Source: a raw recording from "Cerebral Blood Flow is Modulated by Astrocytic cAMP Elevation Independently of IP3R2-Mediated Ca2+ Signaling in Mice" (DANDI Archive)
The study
Astrocytes wrap the brain's blood vessels. The authors ask whether raising astrocyte cAMP changes vessel diameter, and whether that needs calcium release through the IP3 receptor type 2 (IP3R2). bPAC, a bacterial enzyme that makes cAMP under blue light, was expressed in mouse cortical astrocytes by AAV.

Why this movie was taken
It is one of many recordings from IP3R2 wild-type and knockout mice given blue light, with control mice and startle or whisker stimulation as comparisons. Here: an awake wild-type male, 15 weeks, bPAC in astrocytes, somatosensory cortex from above, one-photon macroscope. Albumin-mScarlet labels blood plasma; astrocytes, cAMP and calcium are not shown. Left: fluorescence. Right: smoothed change from the first 14 s, -5% (black) to +5% (white). Bright lines on both walls mean widening, dark lines narrowing, one of each movement. Blue light: 14.2 to 15.2 s; its camera leak can dim all vessels then. The clip runs 0 to 89.4 s, an excerpt, three raw frames averaged per frame (about 0.6 s apart). Small sideways shifts were corrected and broad brightness changes divided out; slow, even brightening can come from background bleaching. Scale not recorded.

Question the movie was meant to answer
Does surface vessel diameter change after the blue-light pulse and, if so, in which vessels, in which direction and when?

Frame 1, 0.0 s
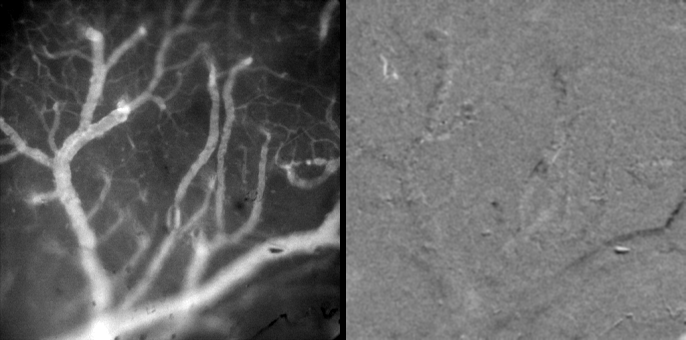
The brain surface circulation is being filmed as albumin-mScarlet in the plasma fills each vessel's lumen, so the width of a bright vessel reports its diameter. One large tree gathers tapering branches, several of which end in blunt tips where they probably join vessels rising from the cortex, and a fine capillary mesh lies between them; this converging tree looks venous. The broad trunk is harder to place: it forks, and a short side vessel reaching it seems to continue faintly on its far side, as if the trunk crossed over it. Pial arteries often cross veins, so the trunk and the winding, even-calibre vessel that reaches its lower end may be arterial, but without a wall marker or visible flow direction this is a guess.

Smooth muscle around arterioles normally sets their diameter, constricting as its calcium rises and relaxing as it falls, while venules have little contractile wall and change mostly passively. Astrocytes, unseen here, form the surface glial layer beneath pial vessels and wrap penetrating vessels with endfeet, from which they can release vasoactive signals. The blue pulse at 14.2 s should make bPAC raise astrocyte cAMP, testing whether that alone shifts vessel tone in an animal with intact IP3R2.

For now the vessels are at resting tone: the change map is mostly flat grey, with no vessel outlined by matching lines on both walls. The dark line along one edge of the trunk and scattered specks are unpaired, fitting slight movement or ongoing flow fluctuations in an awake mouse rather than a diameter change.

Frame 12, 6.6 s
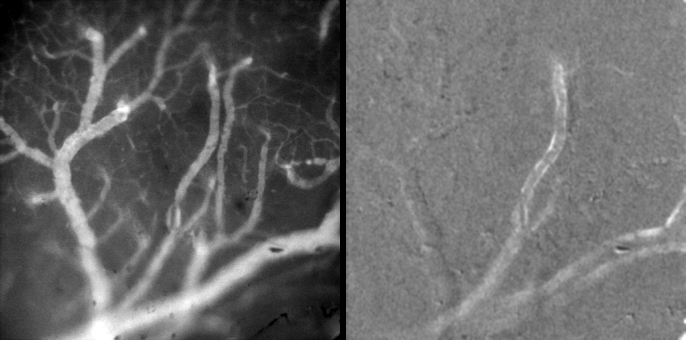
Before any blue light, one vessel path is already changing calibre on its own. The winding central vessel, which runs from a blunt tip toward the trunk, first narrows by about 7% at 3.0 s, with dark lines on both walls and weaker narrowing of its side branch and the trunk. It then widens by about 8% at 4.2 s, eases by 5.4 s and widens again by 6.6 s, when the trunk has also brightened along both margins. Its slender neighbour and the large branching tree stay within about 2% of their mean width, so this is not a general response.

In awake mice, surface arterioles fluctuate spontaneously while venules hardly change (PMC12096159), so the selectivity suggests that the central vessel, and probably the trunk, are arterial, with smooth-muscle tone varying. A reversal within about 1.2 s is nevertheless fast for vasomotion, usually around 0.1 Hz. Pressure acting on the wall, or shifts in the balance of plasma to red cells, may contribute, since much of the lumen brightens too.

Light-driven bPAC cannot be the cause, so a later response must outlast or exceed these swings.

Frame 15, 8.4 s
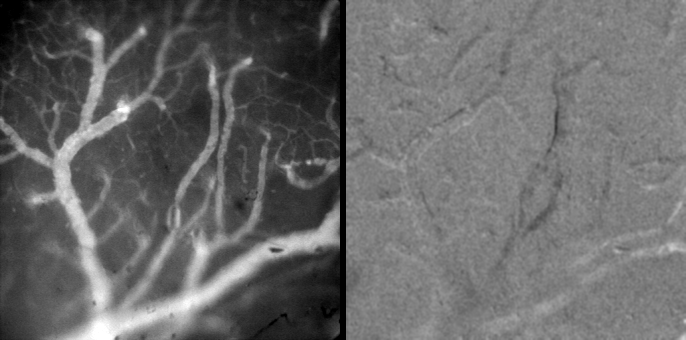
The central vessel completes a spontaneous swell and drops slightly below its average width, still well before the blue light. It peaks at 7.2 s, about 9 to 10% wider, with bright lines on both walls; this weakens by 7.8 s, and by 8.4 s the upper part is about 5% narrower than average. The trunk swells with it, by 6 to 8% at 7.2 s with both margins bright, but deflates more slowly and is still 2 to 3% wide at 8.4 s.

Two walls moving apart together over several frames make this real widening. That the trunk and central vessel share it while the large tree stays still suggests a brief relaxation of smooth muscle along one arterial path; a rise in venous pressure would be expected to reach the tree too. A body movement or arousal could have triggered it, but behaviour is not recorded here.

The dark trace now on the central vessel is stronger on one wall higher up, and the large tree has opposite signs on its two walls, so some displacement accompanies the slight narrowing. The side branch darkens more broadly, through narrowing or reduced plasma signal.

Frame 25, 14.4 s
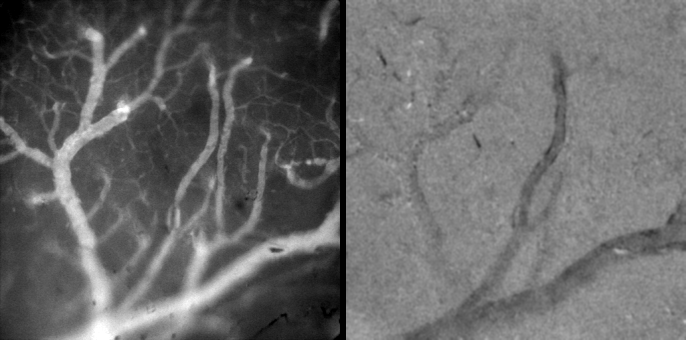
Even before the light arrives, the central vessel swings between wide and narrow about every two seconds. It widens slightly at 9.6 s, narrows along both walls at 10.2 s and more deeply at 10.8 s, by about 9%, is back near rest at 11.4 s, widens by about 7% in its upper part at 12.0 s and is narrow again at 13.2 s. The trunk takes a smoother course, sliding from slightly wide to 4 to 5% narrower than average by 13.2 s, with both margins clearly dark at 12.6 and 13.2 s.

The two seem to share a slow loss of calibre, with faster swings added mainly in the central vessel, while the slender neighbour stays nearly flat. Changing smooth-muscle tone along one arterial path could give the slow part; the fast part is quick for vasomotion and its origin is open.

At 14.4 s the blue pulse has just begun. Darkening now fills the trunk's lumen and faintly reaches the large tree, so light leak probably adds to any narrowing. Leak alone does not explain the uneven pattern, much of which was already present. A bPAC-driven vascular response is unlikely within about 0.2 s, and any later narrowing must be judged against these pre-existing swings.

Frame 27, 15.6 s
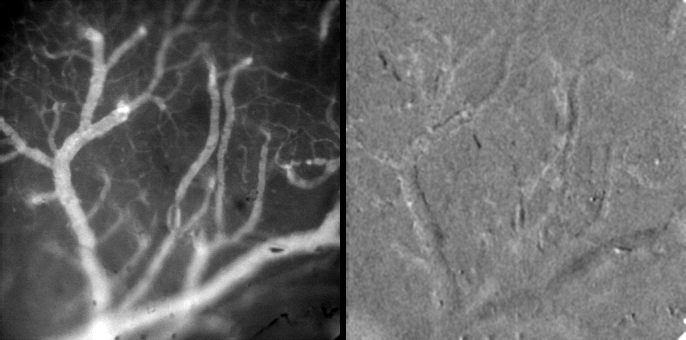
The central vessel regains its resting calibre or plasma signal, ending the downward swing that began before the light. Its darkening is already patchy at 15.0 s, with the pulse still on, and has gone by 15.6 s. Light leak alone therefore cannot explain that dip, although its end may contribute to the final recovery. The trunk recovers only partly, remaining faintly dark along its lumen.

No vessel shows a convincing diameter response yet. At 15.6 s the large tree, the slender neighbour and the short vessel beside it carry one bright and one dark wall line, the mark of displacement. The large tree appears to move one way and the two smaller vessels the other, so the cortex probably deformed or tilted slightly. A body movement, perhaps a reaction to the flash, could do this, but behaviour is not shown.

bPAC should by now be raising astrocyte cAMP, unseen here; any effect on vessel tone would still need downstream signalling to reach the vessel wall.

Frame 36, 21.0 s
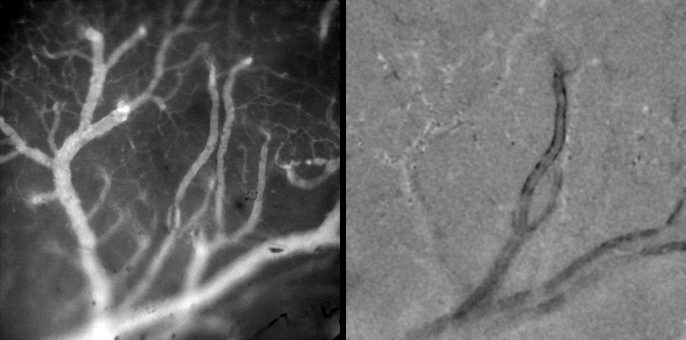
The central vessel, its side branch and the trunk first narrow about 4 s after the blue light began, then reopen and narrow again. The path widens at 16.2 to 17.4 s, by about 6%, much as it did before the light. At 18.6 s both of its walls carry continuous dark lines and its upper part is about 10% narrower; by 19.2 to 19.8 s it is at rest or slightly wide. It narrows once more at 20.4 s, mainly along one wall, and by 21.0 s along both, by about 11%, with the trunk about 5% narrower.

The large tree and slender neighbour do not narrow. A change on both walls confined to one connected path suggests contracting smooth muscle, and optogenetic work shows that pial arterioles can begin to constrict within about 0.3 s of their muscle being driven (PMC9481242). The responding path is therefore probably arterial.

The delay would allow astrocyte cAMP to trigger a constricting signal, but dips of 7 to 9% came before the light. Only persistence, or much greater depth, would separate this from spontaneous changes.

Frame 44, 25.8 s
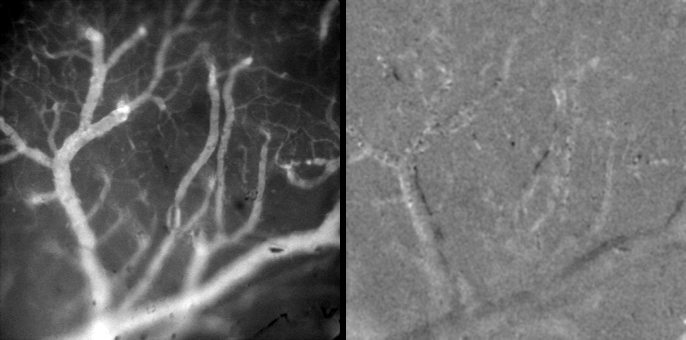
The central vessel does not hold its constriction; it narrows and recovers repeatedly. Its paired dark wall lines largely fade by 21.6 s, return along both walls at 22.8 to 23.4 s with a narrowing of about 10%, shrink to a short stretch by 24.0 s, partly return at 25.2 s and are mostly gone by 25.8 s, when the side branch is faintly bright.

Recovery from a 10% narrowing within about 0.6 s is quick for smooth muscle relaxing alone; arterial pressure pushing the wall out as tone falls could speed it. Similarly fast reversals occurred before the light, so speed does not mark a light response. It does not make the vessel a vein either, since the tapering tree that looks venous stays still.

The trunk stays darker throughout, weakening but still visible at 25.8 s, so a slower small narrowing or loss of plasma signal underlies the swings there. The large tree's one bright and one dark wall show displacement. About 11 s after the light, no sustained diameter response attributable to astrocyte cAMP is established.

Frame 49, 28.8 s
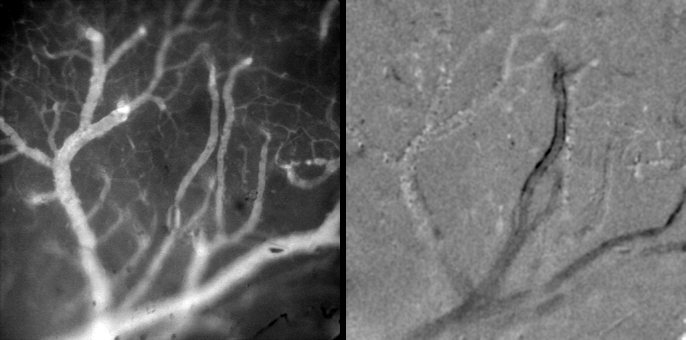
The central vessel now constricts along its length again, slightly more than before, about 14 s after the light began. One wall darkens from 26.4 s and both show faint lines at 27.0 s, but at 27.6 s the change is again mainly one-sided. By 28.2 s both walls carry dark lines from the blunt tip to the trunk, and these deepen at 28.8 s to a narrowing of about 12% as the side branch narrows too. The trunk darkens progressively and narrows by 4 to 5%, mostly along one margin, so displacement may contribute there.

The slender neighbour and large tree do not narrow, and a faint upper branch brightens slightly. A general fall in venous pressure should affect them as well, so smooth muscle contracting along a pial arteriole remains the better reading, though vessel type is unproven.

The delay would suit an astrocyte cAMP effect, but movement-related arousal or larger spontaneous vasomotion could also explain it. Persistence is the next test.

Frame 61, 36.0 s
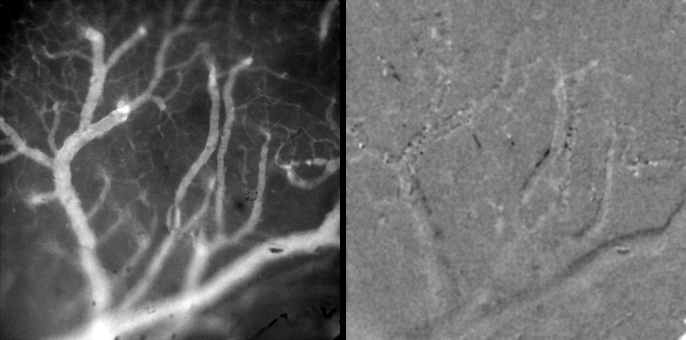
The central vessel reopens and constricts again several times, staying on the narrow side for about six seconds before it widens past rest. Its upper part nearly recovers at 29.4 s, but by 30.6 s both walls are dark again, with a narrowing of about 9%. After a partial recovery at 31.2 s it is 7 to 9% narrow from 32.4 to 34.2 s, returns near rest at 34.8 s, and at 36.0 s its upper part is slightly wide. The trunk stays 3 to 6% narrow from 28.8 s until about 35 s, so a slower constriction seems to underlie the faster swings in both.

The path then reopens, so even this longest narrowing is not lasting. A slow fall and recovery of tone over several seconds fits smooth-muscle vasomotion if the path is arterial; venous pressure swings are harder to square with the quiet neighbours. Astrocyte cAMP might deepen such a rhythm, but arousal could too.

One mid-length wall of the central vessel stays dark throughout, as does one trunk margin, fading late; being stronger on one side, these include some displacement. The large tree shows no clear diameter change.

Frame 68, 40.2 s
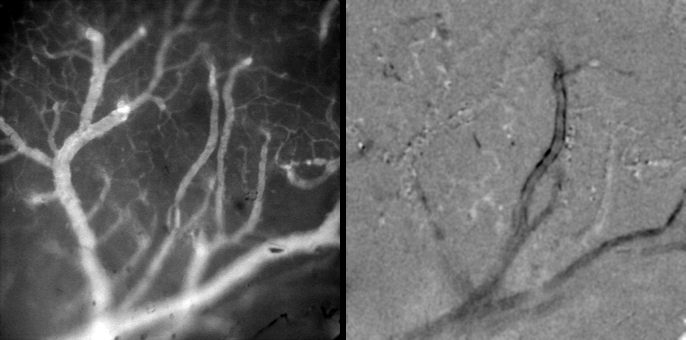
The central vessel swells slightly, then constricts along its whole length, again reversing its calibre within a few seconds. Its upper part is bright at 36.0 to 36.6 s and close to rest by 37.2 s. Both walls are dark at 38.4 s, hold through 39.0 s, and deepen steadily to 40.2 s, about 26 s after the light began. The side branch and the fine twig at the blunt tip darken too, so the narrowing spans a connected tree.

The slender neighbour shows no paired narrowing, and the short vessel beside it stays slightly bright along its lumen. That selectivity again favours smooth muscle contracting in a pial arteriole over a general pressure change. The trunk margin I attributed to lasting displacement nearly clears at 36.6 s and darkens with this constriction, so part of it probably reflects real narrowing, perhaps of an artery alongside.

Astrocyte cAMP could be deepening a vasomotion rhythm, but the preceding swell argues against one sustained response, and arousal remains possible.

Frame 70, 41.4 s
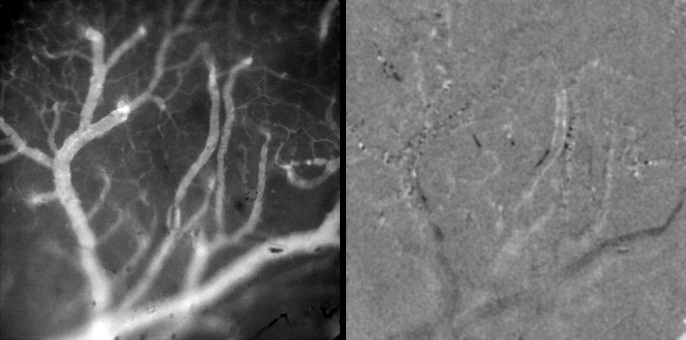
The central vessel springs open from one of its deepest narrowings so far, again failing to sustain a response, about 27 s after the light began. Its paired dark wall lines, which took about 2 s to build, are almost gone one frame later at 40.8 s, a gain of about 14% in width. By 41.4 s its upper part has bright lines on both walls, and the lower stretch and side branch are faintly bright, about 5% past resting calibre in the upper part.

Smooth muscle relaxing alone would seldom open a vessel this completely in about 0.6 s, so pressure in the lumen probably helps push the wall out. That could happen in an artery as its tone falls; a refilling vein is the alternative, but the still large tree argues against it.

The trunk margin lightens but stays dark, recovering less completely and more slowly. One short stretch of the central vessel's wall also stays dark and unpaired, supporting local displacement there. Astrocyte cAMP might influence these swings, but no lasting diameter change is established.

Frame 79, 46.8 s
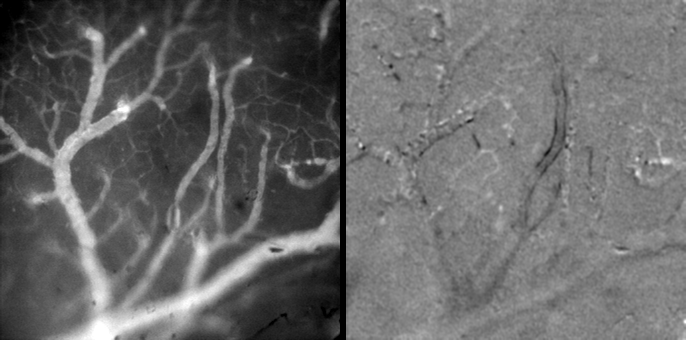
The central vessel stays wide for about two seconds and then constricts along its length, about 32 s after the light began. Its upper part is 3 to 6% wide from 42.0 to 43.8 s, with the side branch bright at 43.2 s. From 44.4 to 46.2 s it is slightly narrow, with one persistently dark, unpaired wall stretch. At 46.8 s paired dark lines run down it and its side branch, and the shared lower stretch darkens too.

The trunk follows only the slow part: its dark margin clears between 42.0 and 43.2 s, its lumen turns faintly bright, and it stays near rest or slightly wide, apart from a thin dark far edge, as the central vessel begins to narrow. The smaller vessel may therefore add local changes of tone to a slower rhythm shared with the trunk, as in arterioles with their own smooth muscle, although what drives the fast swings is unresolved.

The large tree's upper limb shows opposite-signed walls at 46.8 s, so movement, and perhaps arousal, may accompany this constriction. Recurring reversals resemble vasomotion, which astrocyte cAMP might deepen, but no sustained response is established.

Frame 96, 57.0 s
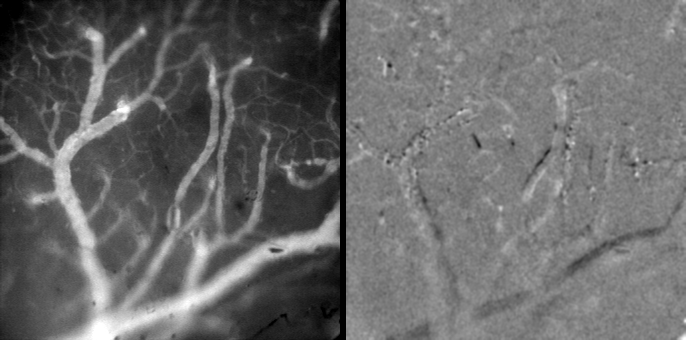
The central vessel makes its deepest narrowings so far, then reopens past resting calibre, and soon repeats the cycle. Continuous dark lines mark both walls at 48.6 and 50.4 s, with a narrowing of 13 to 14%, partly relieved at 49.2 s and reaching through the shared lower stretch to the trunk. One frame later, at 51.0 s, it is slightly wide, and it stays so at 51.6 s. It then narrows again by about 12% at 52.8 s, along both walls and the side branch, remains about 9% narrow at 54.0 to 54.6 s, nears rest at 55.2 s, dips at 56.4 s and is slightly wide by 57.0 s.

The trunk joins, 6 to 7% narrower at 50.4 s with both margins dark in places, and recovers less. That both change together while the large tree and slender neighbour do not supports one arterial path. Reopening within about 0.6 s is still too quick to be explained comfortably by muscle relaxing alone, so pressure in the lumen may help.

The path is narrow for much of 48 to 57 s, but it reopens fully between dips. Astrocyte cAMP or arousal might deepen these swings; the reversals argue against one sustained response.

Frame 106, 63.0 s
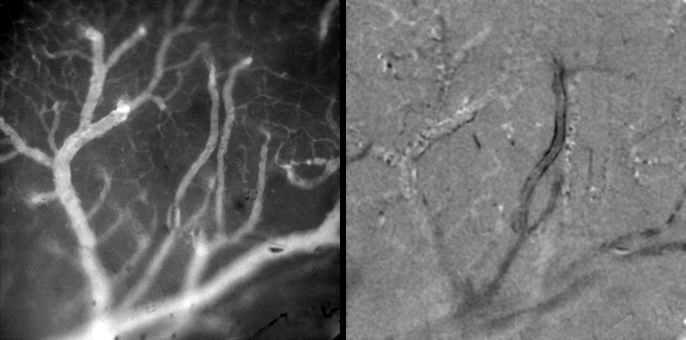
The central vessel alternates between wide and narrow within one or two seconds, ending in a deep constriction about 49 s after the light began. Paired dark walls at 58.2 s weaken by 58.8 s. The vessel, its side branch and shared lower stretch are bright together at 60.0 s, about 5% wide in the upper part, dark at 61.2 s, near rest or faintly bright at 61.8 s and strongly dark at 63.0 s, about 11% narrow, down to the trunk.

Arteriolar vasomotion usually peaks near 0.1 Hz (PMC12096159), so these quick reversals are not a simple vasomotor cycle. They recur about every two seconds, much as before the light, and remain confined to the same path. Fast pressure changes acting on a compliant arterial wall, or muscle tone varying faster than usual, could each contribute; the movie cannot say which.

Opposite-signed walls on the large tree's upper limb at 61.2 and 63.0 s show that tissue shifts accompany the narrowing. The trunk's margin clears at 60.0 s but then follows only partly. These rapid reversals could mask a slow, small cAMP effect, but show no sustained one.

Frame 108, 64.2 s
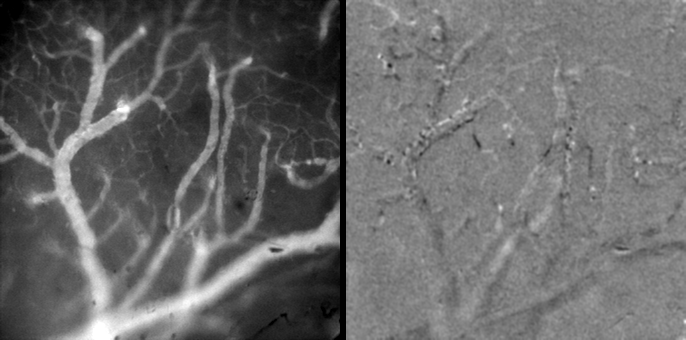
The central vessel holds its constriction for one more frame, then reopens abruptly to about resting calibre or slightly beyond, 50 s after the light began. Both walls are still dark at 63.6 s, about 10% narrow, but the side branch and the twig at the blunt tip have already begun to recover; by 64.2 s the vessel, side branch and shared lower stretch are faintly bright. The lower stretch brightens mainly along its core, with faintly dark flanks, so more plasma signal or a focus change may contribute there as well as any widening.

Once again the wall reopens within about 0.6 s, faster than muscle relaxing alone would be expected to allow, so the vessel is probably pushed open from within as well. Its type remains unproven. The trunk lightens only partly, lagging behind the smaller vessel.

The large tree's upper limb keeps opposite-signed walls after the vessel reopens, so the link between that tissue shift and narrowing now looks weaker. Again, no sustained cAMP-driven diameter change is established.

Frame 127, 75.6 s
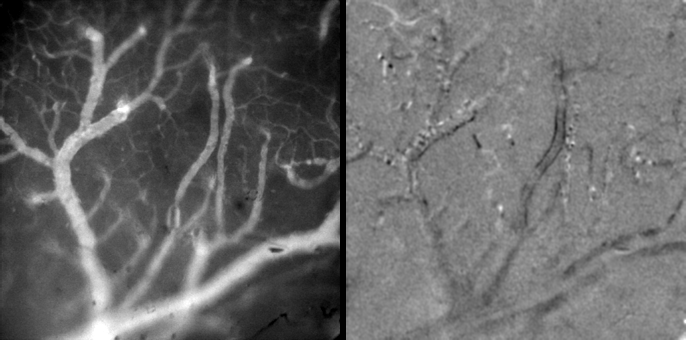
The central vessel keeps cycling, narrowing clearly at 65.4, 70.8, 73.2 and 75.6 s, up to about 61 s after the light began. At 65.4 s both walls are dark, about 7% narrow. From 66.6 to 69.6 s the vessel varies around rest and swells by about 4% at 69.0 s, with its upper part and shared lower stretch bright. It then narrows along both walls, side branch and twig by about 12% at 70.8 s, is slightly wide at 72.0 s, narrows by about 9% at 73.2 s, rests at 73.8 to 74.4 s and is narrow again at 75.0 to 75.6 s.

The trunk takes part in the deeper narrowings, by 4 to 5% at 70.8, 73.2 and 75.6 s, and keeps one dark margin at 72.0 s while the central vessel is wide, so it again follows only partly. The large tree's stem has one bright and one dark wall at 69.6 and 72.0 s, showing that tissue displacement accompanied the swell.

The interval has one milder stretch of about four seconds but no lasting return to rest and no lasting constriction. Repeated swings on the same path again look like a property of that vessel, and a late dip cannot be tied to the pulse.

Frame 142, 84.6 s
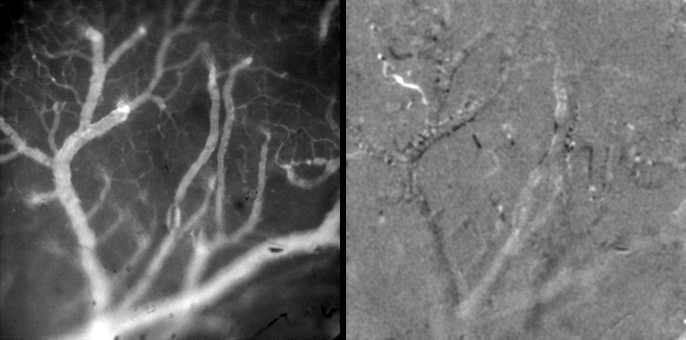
The central vessel continues its rapid swings, ending slightly wider than rest about 70 s after the light began. By 78.6 s its upper part and shared lower stretch are bright. After a mild dip and near-rest at 80.4 s, it narrows strongly by 81.6 s, by about 14%, with dark paired walls continuing through the side branch to the trunk. It mostly reopens by 82.8 s, narrows again by about 9% at 84.0 s and is slightly wide one frame later. The trunk's margins darken at 81.6 s, about 5% narrower, and recover by 84.6 s. The large tree's stem has opposite-signed walls at 78.6 and 84.6 s, so tissue displacement again accompanies the swell. None of this is sustained.

Separately, one capillary segment beside the large tree brightens at 76.8 s, first at one swollen spot and along its length, and keeps building until about 83 s through all the central vessel's swings. Plasma has probably replaced red cells in it, as happens when red-cell entry stops or flow is rerouted; brief stalls of single capillaries are known from mouse cortex (PMC12340613). A finer vessel above it slowly loses an earlier excess of signal. Neither change shows a cAMP-driven diameter response.

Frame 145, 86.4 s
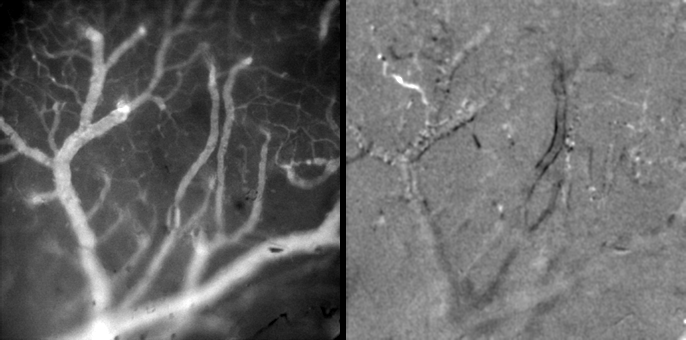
The central vessel swells further, then collapses into another strong narrowing within about 1.2 s, some 72 s after the light began. At 85.2 s it is bright from the blunt tip through the side branch and shared lower stretch, about 6% wide in its upper part. By 85.8 s faint paired dark lines appear at mid-length while its upper and lower parts are still slightly bright; at 86.4 s both walls are dark, about 8% narrower than rest, along with the side branch and the tip's twig.

The trunk swells with it, by about 3%, and the short vessel near the slender neighbour brightens along its lumen, so a brief rise in pressure or plasma content may reach beyond this path. The trunk barely joins the narrowing, darkening mainly near the shared junction. It therefore shares the slower swell more than the fast constriction, which suggests that the smaller vessel also changes locally, as an arteriole with its own muscle could.

The capillary near the large tree stays bright, supporting a lasting change in its plasma content. No sustained cAMP-driven diameter change is visible.

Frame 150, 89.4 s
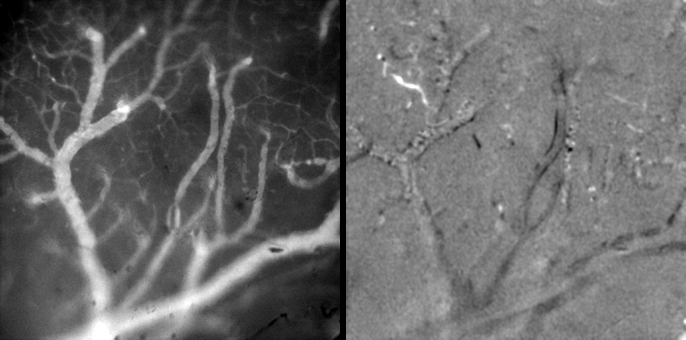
The central vessel completes another fast cycle, then narrows again as the clip ends, about 75 s after the light began. Narrowing deepens along both walls at 87.0 s, to about 13%. Recovery is uneven at 87.6 s, when the side branch has largely recovered but mid-length walls stay dark. By 88.2 s the upper part, side branch and shared lower stretch are bright, and the short vessel near the slender neighbour brightens too. The swell weakens at 88.8 s, and dark walls return at 89.4 s, stronger on one side. The trunk's far margins darken with both narrowings.

Over the whole clip, the same path changes calibre before and after the light, with dips about two seconds apart and swings of similar size. What differs is their average: the central vessel's upper part averages about 4% and the trunk about 2% narrower after the light than in the baseline. But the baseline contains one large swell; outside it the central vessel was already about 2% narrow, and quiet vessels drift narrower by 1 to 2%.

Selective, early-onset fluctuations like these are most like spontaneous changes in arteriolar tone, although their fastest part is unexplained. A small tonic constriction by astrocyte cAMP cannot be excluded, but no sustained dilation or constriction is established.

